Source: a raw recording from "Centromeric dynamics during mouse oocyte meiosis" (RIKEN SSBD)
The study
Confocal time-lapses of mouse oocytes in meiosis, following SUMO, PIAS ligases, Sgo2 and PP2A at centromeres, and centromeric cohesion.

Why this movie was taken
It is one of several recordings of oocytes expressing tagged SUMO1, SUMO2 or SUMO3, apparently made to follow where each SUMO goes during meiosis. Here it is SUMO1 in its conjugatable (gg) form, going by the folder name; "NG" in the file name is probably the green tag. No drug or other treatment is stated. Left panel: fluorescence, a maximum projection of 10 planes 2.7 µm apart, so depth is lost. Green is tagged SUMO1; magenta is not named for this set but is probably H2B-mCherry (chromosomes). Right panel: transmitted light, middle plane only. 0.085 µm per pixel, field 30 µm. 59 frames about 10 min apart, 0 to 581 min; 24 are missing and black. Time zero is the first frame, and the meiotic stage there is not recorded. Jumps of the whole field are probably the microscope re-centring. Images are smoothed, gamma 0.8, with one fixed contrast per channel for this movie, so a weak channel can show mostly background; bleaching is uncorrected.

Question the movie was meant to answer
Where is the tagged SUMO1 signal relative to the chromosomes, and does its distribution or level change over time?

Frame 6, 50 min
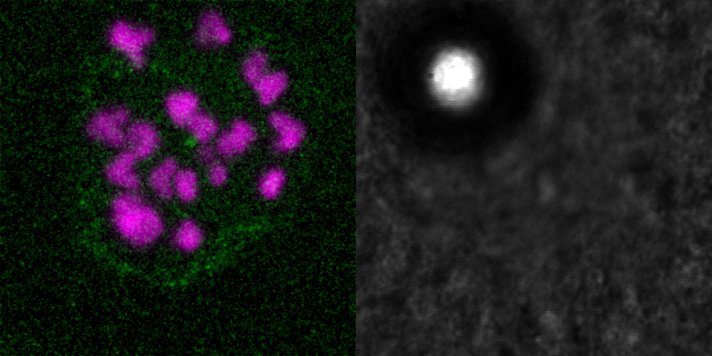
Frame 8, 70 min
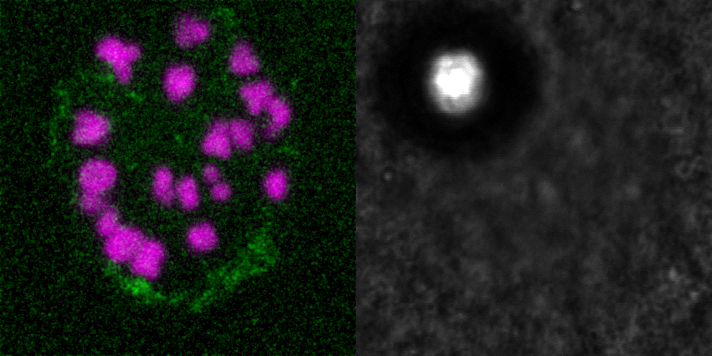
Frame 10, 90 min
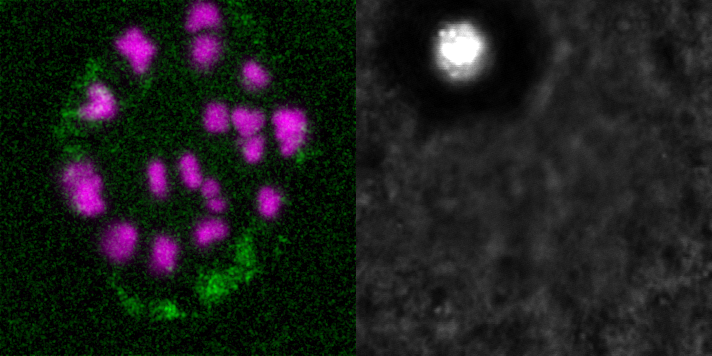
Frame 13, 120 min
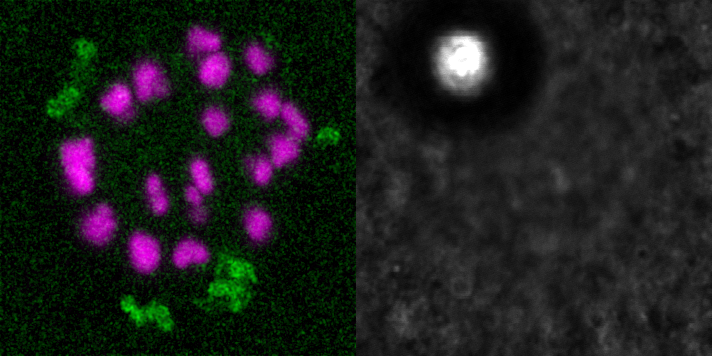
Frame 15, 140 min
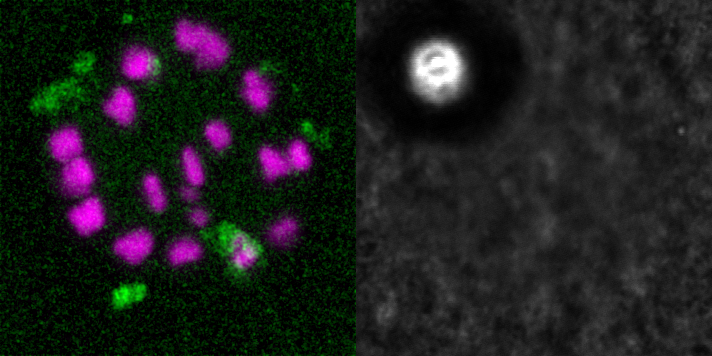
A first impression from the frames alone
A SUMO1 outline becomes sheets, then clumps, then round bodies with dim centres. Seen: a faint outline enclosing all chromosomes (50-60 min) thickens into bands (70-80), breaks into irregular clumps (90-140) and ends as compact spheres (190-210). Several of these look like rings. The order, the rounding and the occasional splitting suggest a material with surface tension, or membrane that closes into vesicles or stacks. The background does not explain it. Known: SUMO1-RanGAP1 sits at nuclear pores and annulate lamellae. Inference: these could be envelope or pore remnants coarsening into shells. Hollow condensates or pole material remain possible. According to the summary, two other SUMO1 oocytes formed similar sheets and spheres, so this is unlikely to be a one-off.

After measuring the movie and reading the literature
SUMO1 outline gathers into round, vanishing bodies
In all four mouse eggs with tagged SUMO1 that were examined, a faint outline or sheets around the chromosomes gave way to round bodies about 1–3 µm wide that faded within a few hours; what the bodies are made of was not tested.

The tests that would identify these bodies (pore, membrane and lamin markers, non-conjugatable SUMO1, fine z-steps) do not exist in this dataset, so what follows is a time course with an inferred identity.

At 50-60 min in the main movie a faint SUMO1 outline surrounds the chromosomes. It thickens into bands, breaks into patches, and by 190-210 min has become round bodies, mostly 1-2.6 µm wide. Area outside the chromosomes rises from 1.3 to 35.6 µm² and falls to zero by 311 min, before anaphase near 451 min; solidity goes from about 0.75 in sheets and clumps to about 0.95, though not smoothly. Brightness fades over several frames, so the bodies do not merely leave the view.

The same order is visible in the three other SUMO1 oocytes opened, 4 of 4 in all. Rounding is measured in three of the four; in L5 the sheet stage is too faint. Anaphase was timed only in the main movie. One SUMO2 and one SUMO3 oocyte lack the later bodies, but two negatives are few, SUMO3 frames are missing at the sheet stage, and a faint SUMO2 rim could escape. A preference for SUMO1 is therefore a lead.

The dim centres are partly supported. Only 6 of 143 single measurements are significant. Pooled bodies over 0.7 µm in radius have cores at 0.92 ± 0.02 of their mid-zone (n = 41 measurements, 4 oocytes), where simulated solid balls give 1.09 and shells about 0.76. With the oocyte as unit, the evidence is about p = 0.08 against a flat profile. Small bodies look solid and the five largest nearly flat. The bodies are neither plain solid balls nor clean shells. Overlapping folds in the projection could contribute.

SUMO1-modified RanGAP1 is known at nuclear pores and annulate lamellae in cell lines (PMC4671610), and starfish oocytes gather pore-dense envelope into small bodies (PMC7028370). Together with the rim start and L4's ribbons and loops, this makes pore or envelope remnants the most likely source, about 60%. Against it, both pore types normally come apart together at mitotic onset, and Nup160 is not described in such bodies. The rim's radius overlaps the chromosome set, so its nuclear origin rests on appearance. A membrane-free condensate is the chief rival; pole material fits poorly, because MTOCs are sorted to two poles while these bodies scatter and vanish. Surface tension, splitting and recruitment are not shown; projection makes summed intensity unreliable and a turning disc may pass for rounding.

The source paper could not be found and its Figure 1E may show these stages. What remains unreported in what was searched is the hours-long sequence itself in mouse oocytes.

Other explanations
1. SUMO1/nucleoporin condensate without membrane (about 22%). For: rounding; flat profiles of the largest bodies; nucleoporin foci in C. elegans oocytes are condensates (PMC10308366, abstract). Against: cores dimmer than simulated solids, ribbons and loops in L4. A lumpy or coated condensate would fit both.
2. Pole (MTOC) material (about 7%). For: MTOCs stretch into ribbons on the envelope and fragment (PMC4501430); SUMO-1 is described at meiotic spindles (PMC4616058). Against: MTOCs are stretched before breakdown and then distributed to two poles; these bodies round up later, lie scattered, and vanish. No pole marker; pole positions not measured.
3. Lamina remnants or ER around the spindle (about 6%). For: ER and lamin A/C lie around the chromosome area (PMC4317492). Against: discrete, temporary bodies.
4. Tag aggregation or over-expression (about 5%). Not testable here: no non-conjugatable or tag-alone movie. Against: the same order in 4/4 SUMO1 oocytes and no bodies in 2 other SUMO oocytes.
5. Projection, display, drift or bleaching. Cannot explain the appearance and fading in 4/4 oocytes against steady background. Projection could still mimic dim centres by overlaying folds, hide face-on rim, and make a disc turning look like rounding (L4 frames 22-24).

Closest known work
NEAREST: PMC4671610 (opened, passages read): SUMO1-RanGAP1 marks nuclear pores and annulate lamellae through RanBP2/Ubc9 in mammalian cell lines. Same: SUMO1 at pore-bearing membrane. Left as new: in mouse oocytes, the time course from rim or sheet to 1-3 µm round bodies that fade in prometaphase I (the bodies' identity with pore membrane is not shown).
PMC7028370 (opened, passages read): starfish oocyte envelope sorts into pore-dense clusters and nucleoplasmic bodies of 200-500 nm at rupture. Same: envelope gathers into round bodies. Differs: species, minutes, size, no SUMO.
PMC13180977 (opened, passages read): RanBP2-dependent annulate lamellae in somatic cells feeding nuclear growth.
PMC11503394 (opened, sections read): lamins and Nup160 in fixed mouse oocytes; no such sheets or spheres in the sections read.
PMC4616058 (opened, passages read): SUMO-1 and SUMO-2/3 in mouse oocytes; no rim-derived bodies in the passages read.
PMC4501430 (opened, passages read): MTOC ribbons and fragments; different order and end point.
PMC4317492 (opened, passages read): ER and lamin A/C around the chromosome area.
PMC10308366, PMC4967450 (not opened, abstracts only): worm nucleoporin condensates; annulate lamellae in fly embryos.

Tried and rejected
- Single-body ring test: 6 of 143 above 3 SE; does not support clean rings. Replaced by a pooled test with simulated solid and hollow controls; its optics and noise are assumed.
- Small bodies (radius under 0.7 µm) 1.10, n = 101, solid-like but not resolvable; largest five 0.98 ± 0.06, against hollowness.
- Rim radius as proof of nuclear origin: rejected; overlaps the chromosome half-extent, and the L5 nucleus attempt gave 6.5 µm.
- Rounding in L5: not measurable.
- Summed-signal rise as recruitment: rejected, because of the projection.
- Early compact green spot inside the chromosome mass (main frames 3-8, L5, L2, L4, also SUMO3): separate structure, and not SUMO1-specific.
- SUMO2/3 detections: early spots in SUMO2 (4-6 µm² in frames 4-5) and SUMO3 (1.4-7.8 µm² in frames 5-10), and 0.2 µm² specks in SUMO3 frames 24 and 26. By eye none is rim, sheet or large sphere.
- Late rise in background green after about 430 min: not pursued.

